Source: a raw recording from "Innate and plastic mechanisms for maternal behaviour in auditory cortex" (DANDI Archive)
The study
Virgin female mice can learn to retrieve isolated pups while co-housed with a mother and litter. The authors imaged calcium in excitatory or inhibitory auditory cortex neurons while playing tones, pup distress calls and calls morphed in tempo. The collection was made to ask how much cortical sensitivity to pup calls is innate and how experience and oxytocin shape it. 'Prototypical' calls have the most common interval between syllables.

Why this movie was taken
It is one recording of many, not chosen for what it shows and possibly uneventful. It is in vivo two-photon imaging of right auditory cortex in mouse EV84 (C57BL/6), a pup-experienced, co-housed virgin. Excitatory neurons carry a calcium indicator (type not recorded); a cell brightens as calcium rises with firing. Prototypical and non-prototypical pup calls were played, but sound times are not stored. One grey panel, scale not recorded. The clip lasts 59.14 s (232 frames, about 0.26 s apart), from raw frames 976-1209 of 1220. It has a 3-frame (0.8 s) running mean, which blurs fast changes, slight smoothing, fixed contrast and gamma 0.7; motion and bleaching are uncorrected.

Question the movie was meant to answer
Do excitatory neurons in this field change in brightness while pup calls are played, and if so which cells, when and how often?

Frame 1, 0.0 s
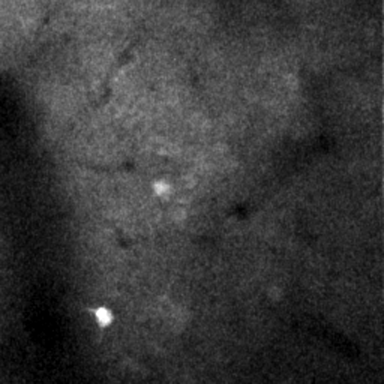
Excitatory neurons of auditory cortex receive sound-driven input from thalamus and from neighbouring cortical cells, while local inhibition keeps their firing brief and selective. When one of them spikes, calcium enters through voltage-gated channels and the indicator brightens. In cortex generally, these signals rise quickly and fade over roughly a second, and many excitatory cells fire sparsely. Pup calls are trains of syllables, so a cell may be tuned to their tempo as well as their pitch. The recording asks whether any cells here respond to such calls in a virgin that has lived with pups.

At this moment most of the population appears quiet or only dimly labelled: a diffuse haze, probably neuropil of fine dendrites and axons, fills the tissue, and only a few faint cell bodies emerge from it. Two somata stand out. One is saturated, with thin processes leaving its body; it could be firing strongly, but heavy indicator expression or a chronically calcium-loaded, unhealthy cell would look the same. The other, nearer the centre, is moderately bright and may be active or simply have a high baseline. The dark bands and spots are probably blood vessels or their shadows. One frame cannot separate activity from resting brightness; only change over time can.

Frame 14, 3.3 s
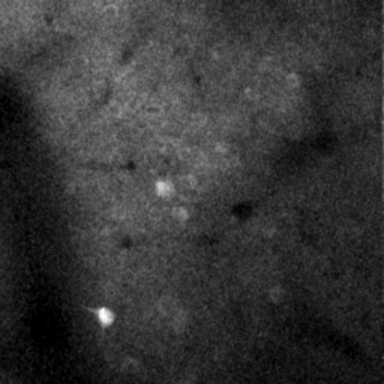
A set of thin dendrites has fired a brief calcium transient. Between the central soma and the upper vessels, a Y-shaped branch and two short segments on either side appear together by 0.5 s, are clearest near 1.0 s, dim by 1.5 s and are gone by 2.3 s. Their shared timing suggests that they belong to one neuron whose soma lies outside this plane, probably a deeper cell whose spikes invaded its dendrites or which fired a dendritic calcium spike. Several co-activated cells are also possible. Brief tissue movement could bring bright processes into focus, but nearby vessels and somata kept their form during the flash, which favours calcium entry.

The two bright somata show no comparable transient. The central one is roughly steady, so its brightness looks more like baseline, but the saturated one is already losing signal, and its clipped core shrinks by about half by 3.3 s. The surrounding neuropil does not fade with it, so it may be clearing calcium from earlier firing. The central cell's dim neighbours are clearer by 3.3 s, but vessel outlines also changed, so a small focus shift may explain this. Without sound times, the dendritic event cannot be assigned to a call.

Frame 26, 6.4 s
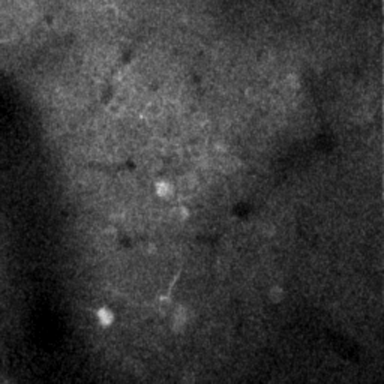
Two more thin processes light up in turn, so dendrites, more than somata, still carry the clearest changes. Beside the upper-left vessels, a branched dendrite is faint at 3.8 s, bright at 4.4 s and nearly gone by 4.9 s. That is brief enough for a calcium transient, probably from a neuron whose soma is out of plane.

The second process, between the saturated soma and its dim neighbour, behaves differently. It emerges at 4.9 s, strengthens through 5.9 s and persists at 6.4 s, while a wavy branch toward the saturated cell shows mainly at 5.4-5.9 s. Sustained or repeated firing could keep calcium high here, but a focus shift probably contributes: over the same interval the saturated soma dims and its process fades, a faint ring-shaped cell below disappears, and the dim neighbour becomes clearer.

The central soma stays nearly steady, which supports a high baseline. The different timing and places suggest separate events, not one population response.

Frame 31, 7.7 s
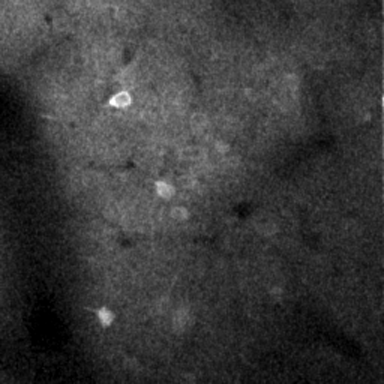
An excitatory neuron beside the upper-left vessel has probably begun firing, giving the first strong somatic calcium signal so far. Its cell body is indistinct at 6.9 s, emerges as a faint ring at 7.2 s and becomes the brightest ring by 7.7 s, at more than twice its resting brightness. The dark centre is probably the nucleus, from which many cytosolic indicators are largely excluded. The running mean would stretch an abrupt calcium rise into such a ramp, so a short burst of spikes could be enough.

Focus is shifting too: the dark vessel segment next to this cell disappears, the saturated soma's process returns, and the central soma's dim neighbour sharpens into a ring. Movement may therefore have brought the cell into view, but no bright soma stood here at 0.0 s, when the saturated cell's process was also visible, which favours real activity.

The sustained process near the saturated soma fades after 6.7 s, through calcium clearance, loss of focus or both. At the far right edge a faint patch brightens near 6.9 s and another, cut off by the frame, near 7.7 s; these could be further active cells or dendrites. No other soma inside the field shows a matching surge, so the response looks sparse.

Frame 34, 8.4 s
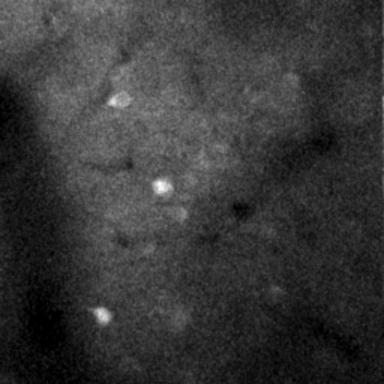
The neuron beside the upper-left vessels is already losing its signal, as expected if a short burst ended and pumps and exchangers are clearing calcium. Its rim stays bright through 7.9 s, weakens at 8.2 s and has lost about half its added signal by 8.4 s, though it is still well above rest. The dark vessel segment beside it returns as the rim fades, so a small change of plane may contribute, but the surrounding neuropil keeps its brightness, which favours clearance.

The central soma brightens over the same interval, by about 40% from 7.7 to 8.4 s, which is probably a small burst of its own. The tissue begins a brief sideways jolt here, and the saturated soma also brightens slightly while its process shortens, so movement may add to the rise. However, the central cell's ring-shaped neighbour stays at the same mean brightness, and a shift alone would hardly raise one soma so much. The two cells may therefore have fired about three quarters of a second apart, but this second event is the less certain one, and no dendrite clearly lights with it.

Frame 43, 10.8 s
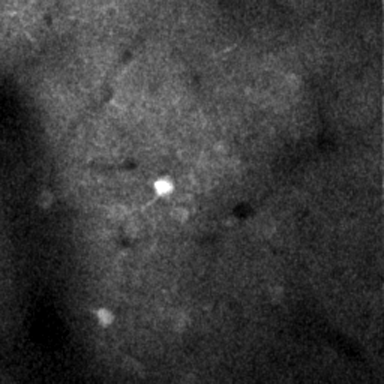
The central neuron has fired a strong burst, and a second soma has very probably fired with it. The central soma fades from 8.4 s and is dull by 10.2 s, then saturates by 10.8 s, when a thin dendrite joined to it also lights up. Spikes that opened calcium channels in the soma and travelled back into the dendrite would brighten both together. Its high resting brightness therefore does not mean it is inactive.

Beside the large dark vessel, a ring-shaped cell that was barely visible starts rising at 10.2 s and reaches nearly three times its resting brightness by 10.8 s. The surrounding tissue does not change with it, so calcium entry explains this better than focus. The two cells lie well apart, so a shared input could link them, but one coincidence may be chance.

The upper neuron fades smoothly to near background by about 9.7 s, even once its neighbouring vessel is steadily in view, which strengthens the case for calcium clearance.

Short dendrites light up in the upper-left corner around 9.2-9.7 s, before the central burst, and other corner branches begin to brighten with the burst. Activity is still confined to a few cells.

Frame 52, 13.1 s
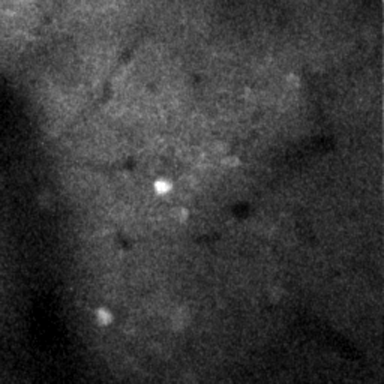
The central neuron is slowly coming down from its burst, and its dendrite loses calcium signal before its soma. The dendrite is faint by 11.8 s and lost by about 13 s, while the soma's saturated core has shrunk to roughly a quarter of its peak area by 13.1 s but is still present. Thin dendrites generally clear calcium faster because they have more pump-bearing membrane per volume; modelling of neocortical spines and dendrites likewise finds that a higher surface-to-volume ratio speeds calcium decay (PMC2034355). Saturation hides the soma's early decline, however. The ring-shaped cell beside the large vessel follows a similar slow course, having lost about half its added signal, which supports a real transient there too.

Another candidate follows: a ring-shaped cell up and to the right of the central soma emerges by 11.8 s, is clearest at 12.3 s and is weaker by 13.1 s, consistent with a small, brief transient. A short process below the central cell peaks earlier, around 11.3 s, and fades over about a second. In the upper-left corner, a second set of dendrites, not the branch lit at 9.2-9.7 s, is brightest near 12.0 s, so several cells are active within about two seconds of the central burst. The saturated cell from the opening is dimmer and no longer saturated, with no burst-like rise.

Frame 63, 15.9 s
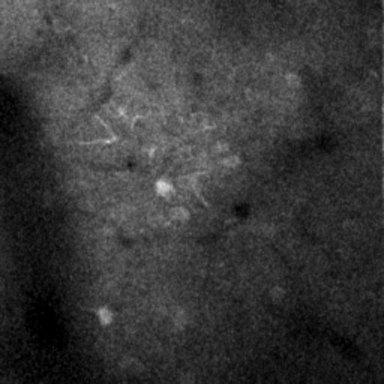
Dendrites spread across the middle of the field have begun a calcium transient, the most widespread so far, and they light in two steps. By 15.4 s the Y-shaped branch and short segments on either side relight, the same places as in the opening flash. By 15.9 s a sharp V-shaped process, a short branch above the central soma and two thin processes beside that soma have joined them. The opening flash showed the first group without the second, so these are probably the dendrites of two out-of-plane neurons that fired a fraction of a second apart, perhaps through a shared input. One neuron with some branches recruited later is also possible. The central neuron is an unlikely source, because its soma does not brighten with the branches.

That soma is no longer saturated by 14.8 s, about four seconds after its burst; such slow recovery suggests a large calcium load, continued firing or slow indicator kinetics. Its outline also changes, its neighbour's ring broadens and the lower-left cell's process returns, so a focus shift may contribute. Most vessels persist, however, and the sudden multi-branch brightening still favours calcium entry.

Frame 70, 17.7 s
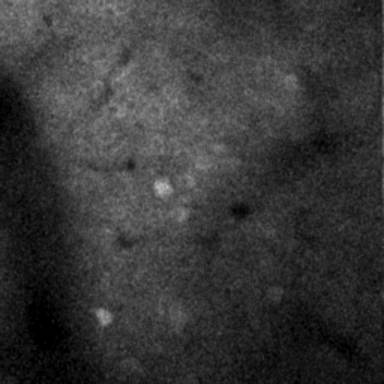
The dendritic transient is over, and its branches fade in the order in which they lit. The Y-shaped branch and short segments that led are mostly gone by 16.4 s. The V-shaped process, which joined later, is still distinct at 16.4 s, a trace at 16.9 s and gone by 17.2 s, and the processes beside the central soma fade a little before it. The same order at onset and offset fits two groups of dendrites firing a fraction of a second apart, each clearing calcium once spiking stopped, although branches of different calibre in one cell could also clear at different rates. The nearby vessels and the lower-left cell's short process remain visible while the V disappears, so calcium clearance explains its loss better than defocus.

A process along the upper-left vessel is clearest near 16.4 s, slightly after the others, but weakly enough that focus could account for it.

The central soma keeps dimming gently, with no new burst. By 17.7 s its outline is rounder and the lower-left cell's process has faded, so a small focus shift probably contributes late on. The ring-shaped cell up and to its right is slightly brighter through about 16.9 s, but its neighbouring ring changes similarly, so this is weak evidence. No soma surges with the dendrites, leaving their source unidentified.

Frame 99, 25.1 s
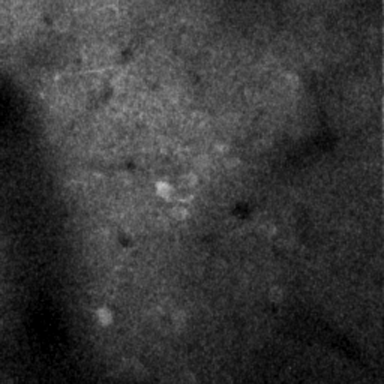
The central neuron has fired again, more weakly than before. Its soma is dim and nearly level until about 19.7 s, rises by about half to a peak near 20.5-20.7 s, then declines through 25.1 s. Its lower-left dendrite brightens faintly with the peak, far less than in the first burst, as expected if fewer spikes invaded it. The nearby vessels hold steady through that rise, which favours calcium entry over defocus.

Other cells flash separately. A short process right of the central soma lights near 19 s. A thin dendrite lower in the field lights near 21 s, where one lit at 4.9-6.7 s. A faint soma beside the lower-right vessel rises to nearly twice its resting brightness from 21.0 s and stays up until about 23.6 s, probably a real transient. At about 22.0 s the V-shaped process below the upper-left vessels relights, with the thin processes beside the central soma, and it is gone by 23.8 s. The Y-shaped branch stays dark this time, so the V group can be active alone and probably belongs to a different neuron. A repeated call or spontaneous firing could explain its return.

By 25.1 s other processes appear beside the upper-left vessels, along the top edge and beside the central soma. Vessel outlines and the neighbours' rims change too, so a focus shift probably contributes here.

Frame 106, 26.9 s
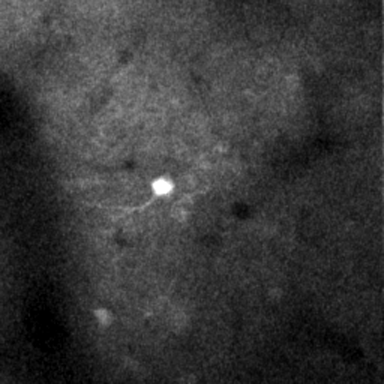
The central neuron has fired another strong burst, its clearest repeat of the 10.8 s event. Its soma is dull and steady through 26.1 s, brightens at 26.4 s and saturates by 26.6-26.9 s, while a long process curving from its lower edge toward the large vessel on the left emerges at 26.6 s and sharpens. Soma and process brightening together fit spikes that open calcium channels in the cell body and travel back into a dendrite. The running mean would spread an abrupt onset over about this many frames. Vessel edges and the neighbour's rim blur slightly by 26.9 s, but such a small focus shift is unlikely to explain so large a rise.

Beforehand, a separate wavy dendrite left of the soma peaks at 25.6 s and fades by 26.4 s, and the short process on the soma's other side also fades. Neither brightens with the burst, so they probably belong to other cells. The lower-left cell shows no matching surge, so activity stays sparse. Whether a call triggered the burst remains unknown.

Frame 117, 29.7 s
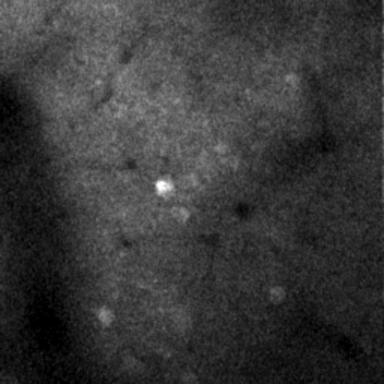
The central neuron is recovering from its second strong burst, and calcium signal falls in the same order as after the first: dendrite before soma. By 27.4 s the far part of the dendrite has faded while the stretch near the soma stays bright; that stretch is faint at 27.9 s and gone by 28.2 s. The soma's saturated area shrinks gradually, leaving only a small bright core by 29.7 s. Faster clearance from thin branches explains this, though the upper-left vessel sharpens at 27.4 s, so a focus shift may have hastened the loss of the far dendrite. The repeated order supports real firing and a large somatic calcium load that takes about three seconds or more to clear.

The cell near the lower-right vessel is faint through 29.2 s and becomes a clear ring at 29.7 s. It may be starting a small transient, but the upper-right cell and the central cell's neighbour also look somewhat clearer late on, so focus could account for it. No other soma fires strongly.

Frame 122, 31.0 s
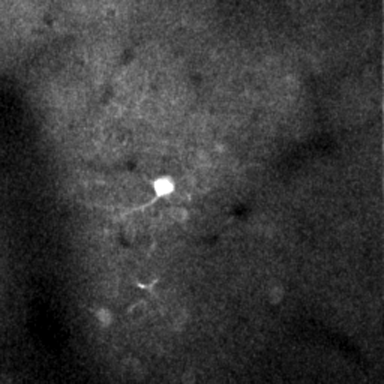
The central neuron has fired its third strong burst, about four seconds after the second and before calcium had fully cleared. Its soma holds steady through 30.2 s, brightens at 30.5 s and saturates over a larger area by 30.7-31.0 s, while the dendrite curving from its lower edge reappears along the same path. The repeated pairing supports spikes that invade this dendrite. The upper-left vessel edges soften late, but that focus shift is too small to explain the surge.

Another dendrite, lower in the field, leads by about half a second: a trace at 29.7 s, clear at 30.0 s, brightest near 30.5-30.7 s and slightly weaker by 31.0 s. A dimmer branch toward the lower-left cell joins from 30.5 s. Its earlier onset suggests a different neuron, perhaps sharing an input with the central one.

The lower-right ring-shaped cell also fires just beforehand. Its rim starts up at 29.7 s, peaks near 30.2 s at about one and a half times rest and is almost back by 31.0 s, a rise far beyond its earlier fluctuations and not shared by the tissue around it. A brief calcium transient therefore explains it better than focus drift. The small dimming of the upper-right cell is too weak to interpret. The trigger remains unknown.

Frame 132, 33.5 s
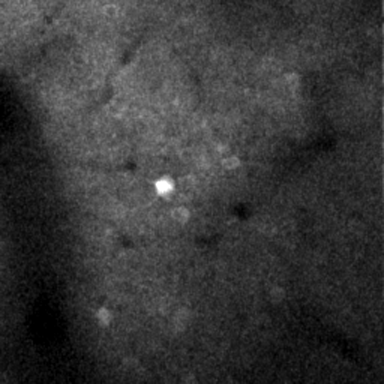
The central neuron is clearing calcium after its third strong burst, again dendrite before soma. Its dendrite is still bright at 31.5 s, weaker by 31.7 s and only a trace from 32.3 s onward, while the soma's saturated area shrinks slowly and still fills much of the cell body at 33.5 s. Three bursts with the same recovery order make repeated firing a much better explanation than movement.

The lower dendrite fades over the same period, from 31.5 s to a remnant at 32.3 s, and is lost by 33.5 s. It began earlier but declines alongside the central neuron's dendrite, so a shared input remains possible without being shown. A short process below the central soma then lights briefly at 32.8 s and is gone by 33.5 s, probably a small separate transient.

The ring-shaped cell up and to the right of the central soma becomes distinct at 33.5 s. It may be starting to fire, but the neighbour's rim and a ring near the top edge sharpen too, so a focus shift is at least as likely.

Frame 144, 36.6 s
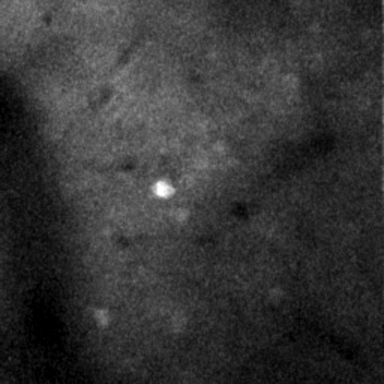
A second neuron, pressed against or overlapping the central one, has very probably fired a strong burst. The saturated patch enlarges from 34.0 s and peaks near 34.6 s, but the new light appears along the lower and lower-right edge of the soma, which stayed flat through all three earlier bursts. The upper edge, which rose each time before, does not surge now. The dendrites differ as well: one process runs to the right, one downward and one to the left, while the familiar lower-left dendrite stays dark. The surrounding tissue keeps its appearance across the rise, so a change of focal plane through one cell is a poor explanation. Two overlapping excitatory somata, each with its own dendrites, fit best.

The new dendrites weaken by 35.1 s and are essentially gone by about 36 s, while the soma stays saturated through 36.1 s. Calcium signal is thus lost from dendrites before soma in this cell too.

The burst follows the first central neuron's third one by about three and a half seconds. Shared input is possible, but nothing here shows it, and without sound times neither burst can be tied to a call.

The soma's sharper drop at 36.6 s comes as its outline changes and the vessels and neighbouring rims blur, so tissue movement adds to clearance. The upper-right ring rises slightly near 33.8 s and fades by 35.6 s, leaving its activity unproven.

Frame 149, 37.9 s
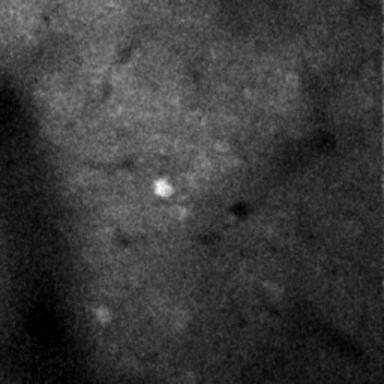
The overlapping central somata are still clearing calcium, mostly the second neuron's after its burst, and no new firing is evident. Their shared bright patch dims gradually, from a saturated core at 36.6 s to a duller, unsaturated body by 37.9 s, and no attached dendrite lights up. Slow pumping of large somatic loads would explain this, with the first neuron still partly loaded from its third burst, as would slow indicator kinetics. Tissue movement adds to it: around 36.6-37.4 s the field jolts sideways and dims slightly, the patch loses its pointed side, the upper-left vessel narrows and the neighbour's rim reappears, so the decline cannot be read as clearance alone.

A thin curved process low in the field shows faintly at 36.9-37.1 s and is lost by 37.4 s, too weak and too close to the movement to count as a transient. The lower-left cell has levelled off at about a third of its opening brightness, so the rest of the field appears quiet.

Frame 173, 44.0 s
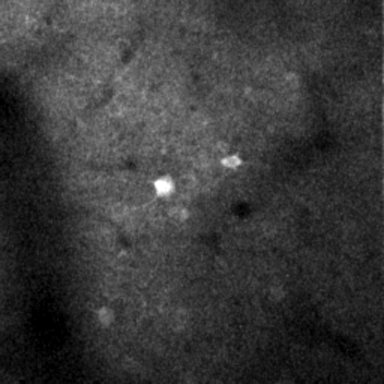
Two excitatory neurons have probably fired close together. The central patch keeps dimming through 43.0 s, then brightens from 43.5 s and saturates by 44.0 s. Its upper edge and its familiar lower-left dendrite light up, so this is the first central neuron again, firing its fourth strong burst about 13 s after its third. The cell up and to its right steps up first, between 41.0 and 42.0 s, holds, then climbs to more than twice its earlier brightness by 44.0 s. The fainter ring beside it and the upper-left vessel change little over that last second, so calcium entry explains this rise better than focus. Shared input or direct connections could link the cells, but one coincidence may be chance.

Before this, a scatter of brief events appears at 38.4-38.9 s: a short process near the lower-right cell, a spot in the upper field and faint branches in the upper-left corner. They follow a tissue jolt by about a second, but the first two are strong and local, so calcium entry is likely.

The Y-shaped dendrite and short segments around it then flash at 41.0 s, leave traces at 42.0 s and are gone by 43.0 s. The pattern matches the opening event and the leading branches at 15.4-15.9 s, but not the V-shaped group at 22.0 s. The same out-of-plane neuron probably fires repeatedly. The central soma does not rise with it, supporting a separate source.

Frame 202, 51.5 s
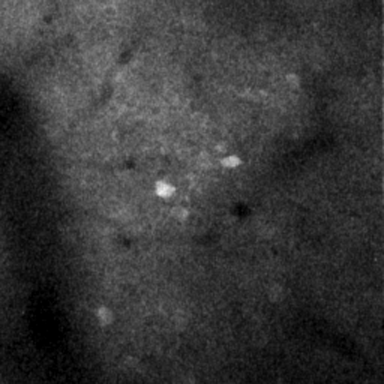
The second central neuron has very probably fired again, less than two seconds after its neighbour's burst. The first neuron's dendrite is already lost by 45.3 s and its soma is dimming, when the bright patch grows anew along its lower and lower-right edge and peaks near 45.8 s. Processes to the right, below and to the left light with it, as at 34.6 s, while the lower-left dendrite stays dark. The surrounding tissue does not change. The long saturation that follows, ending by about 50.4 s, is thus mainly this second calcium load clearing on top of the first, and the patch is dull by 51.5 s.

The cell up and to the right keeps firing in steps. It rises again from 45.1 s together with the second central neuron, to more than three times rest by about 46 s, dips by 47.4 s, climbs back to a similar peak near 48.1-48.6 s with a thin process at its tip, and declines through 51.5 s. The dip is faster than the later decline, so slight local movement may shape it, but its surroundings hold steady, which favours repeated bursts. Its second rise alongside a central neuron makes a shared input more plausible, without proving one.

A short process below the central patch lights near 48.9 s, and faint branches on its right emerge at 51.5 s, probably from other cells.

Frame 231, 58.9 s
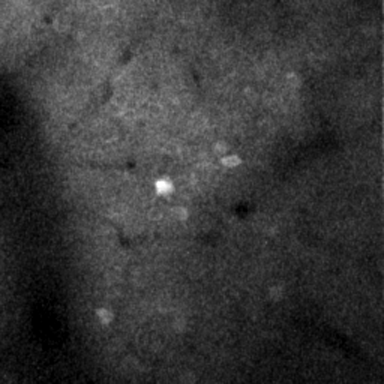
The first central neuron has fired a fifth strong burst, again with calcium rising in soma and dendrite together. The central patch stays dull until about 56.1 s, then saturates by 56.8 s with the lower-left dendrite lit and the upper edge bright, while the second neuron's lower edge stays flat. By 58.9 s the dendrite is almost gone and the saturated core has shrunk, repeating the earlier recovery order. Nearby vessels keep their form across the rise, which favours firing over focus.

The cell up and to its right does not join this time. It shows another step near 53.2-53.5 s, along with a thin process just below the central patch, then fades to its lowest near 57.3 s, during the burst. The pairing at 44.0 s was therefore not a fixed coupling.

One upper-left corner branch lights near 53.5 s, and a second corner set is bright from about 54.8 to 57 s, ahead of this burst. The second set lit with and after the first burst at 10.8 s rather than before it, so there is no constant order between them.

About a second after the central burst, the Y-shaped dendrite and its short segments flash again near 57.9 s and fade by 58.9 s, their fourth appearance. One out-of-plane neuron firing repeatedly remains the likeliest source. The bursts are irregularly spaced, and without sound times none can be tied to a call.

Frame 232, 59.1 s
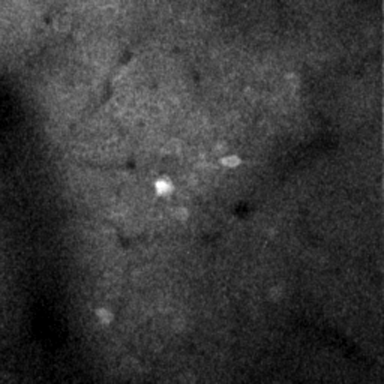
The first central neuron is still clearing calcium from its fifth strong burst: its saturated core shrinks slightly and its dendrite does not relight. A quarter of a second is too short to show more of a recovery that took about three seconds or longer after earlier bursts.

The cell up and to its right continues a rise that began about half a second earlier and is now roughly a third brighter than then. This could be the start of another transient, cut off by the end of the clip. The upper-left vessel sharpens and nearby rings blur, however, so a small shift of plane may contribute.

Over the whole clip, excitatory activity is sparse but involves more than one soma. Two overlapping central neurons burst independently, one five times strongly and about twice weakly, the other twice. The upper-right cell has a long stepwise episode from about 41 s. The cell beside the upper-left vessels, the cell beside the large vessel and two lower-right cells each show one transient, and several dendrite groups flash repeatedly. The lower-left cell never surges; it fades to about a third of its opening brightness while the tissue around it stays constant, so it may have been clearing calcium from firing before the clip. Without sound times, these events could be call-driven or spontaneous.

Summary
Excitatory neurons of auditory cortex integrate thalamic and local input under inhibition. Spikes let calcium in through voltage-gated channels, and pumps then clear it, so the indicator brightens and fades. Here activity was sparse and dominated by a bright central patch that is very probably two overlapping neurons. The first fired strong bursts at about 10.8, 26.9, 31.0, 44.0 and 57 s, with weaker events near 20.6 s and, less surely, 8.4 s; its lower-left dendrite brightened with each strong burst and faded before the soma. The second fired at about 34.6 and 45.8 s and lit different dendrites. The cell up and to their right rose in steps from about 41 s to more than three times rest, peaking near 46 and 48.3 s, with another step at 53.3 s and a new rise as the clip ends. Single transients occurred in the cell beside the upper-left vessels (7.7 s), a cell beside the large dark vessel (11.0 s) and two lower-right cells (about 21.2 and 30.2 s). Dendrites without a visible soma flashed in recurring groups. The lower-left cell faded from saturation to about a third of its brightness over some 35 s. Brief tissue movement complicates smaller changes.

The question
The movie answers this partly. Excitatory neurons do change brightness: the first central neuron strongly five times (10.8, 26.9 and 31.0 s show soma and dendrite lit together), the second twice (34.6 and 45.8 s), the upper-right cell in one long stepwise episode (41 s onward), and four other cells once each. Most remaining visible somata showed no clear transient. Whether pup calls caused any of this cannot be answered, because sound times are missing and the first neuron's strong bursts are irregular (about 4 to 16 s apart). Saturation hides burst size.

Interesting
1. The central patch holds two independently active units. At 34.6 and 45.8 s the lower edge and a different set of dendrites brightened, while the upper edge and lower-left dendrite that marked the other five bursts did not, and the surroundings stayed the same. Two overlapping neurons explain this best; one cell sampled at two depths is a weaker alternative. My confidence is high that the sources differ. A z-stack or sparse structural label would settle it.

2. Dendrites recurred as fixed groups. A Y-shaped group lit at 1.0, 15.6, 41.0 and 57.9 s, and a V-shaped group at 15.9 and 22.0 s; they lit almost together only at 15.6-15.9 s. Each group may be one out-of-plane neuron, or local dendritic spikes may occur. My confidence is high that the patterns repeat, moderate that each is one cell. Volumetric imaging could trace the branches to their somata.

3. The lower-left cell's signal fell smoothly, with a time constant near 10 s, to a steady level. The constant neuropil argues against general bleaching, and neighbours showed no matching drift. Clearance after firing before the clip could explain it, but the fall is slow for that, and a calcium-overloaded cell or a local shift is possible. Confidence is low. The earlier raw frames and a calcium-independent second label would help.

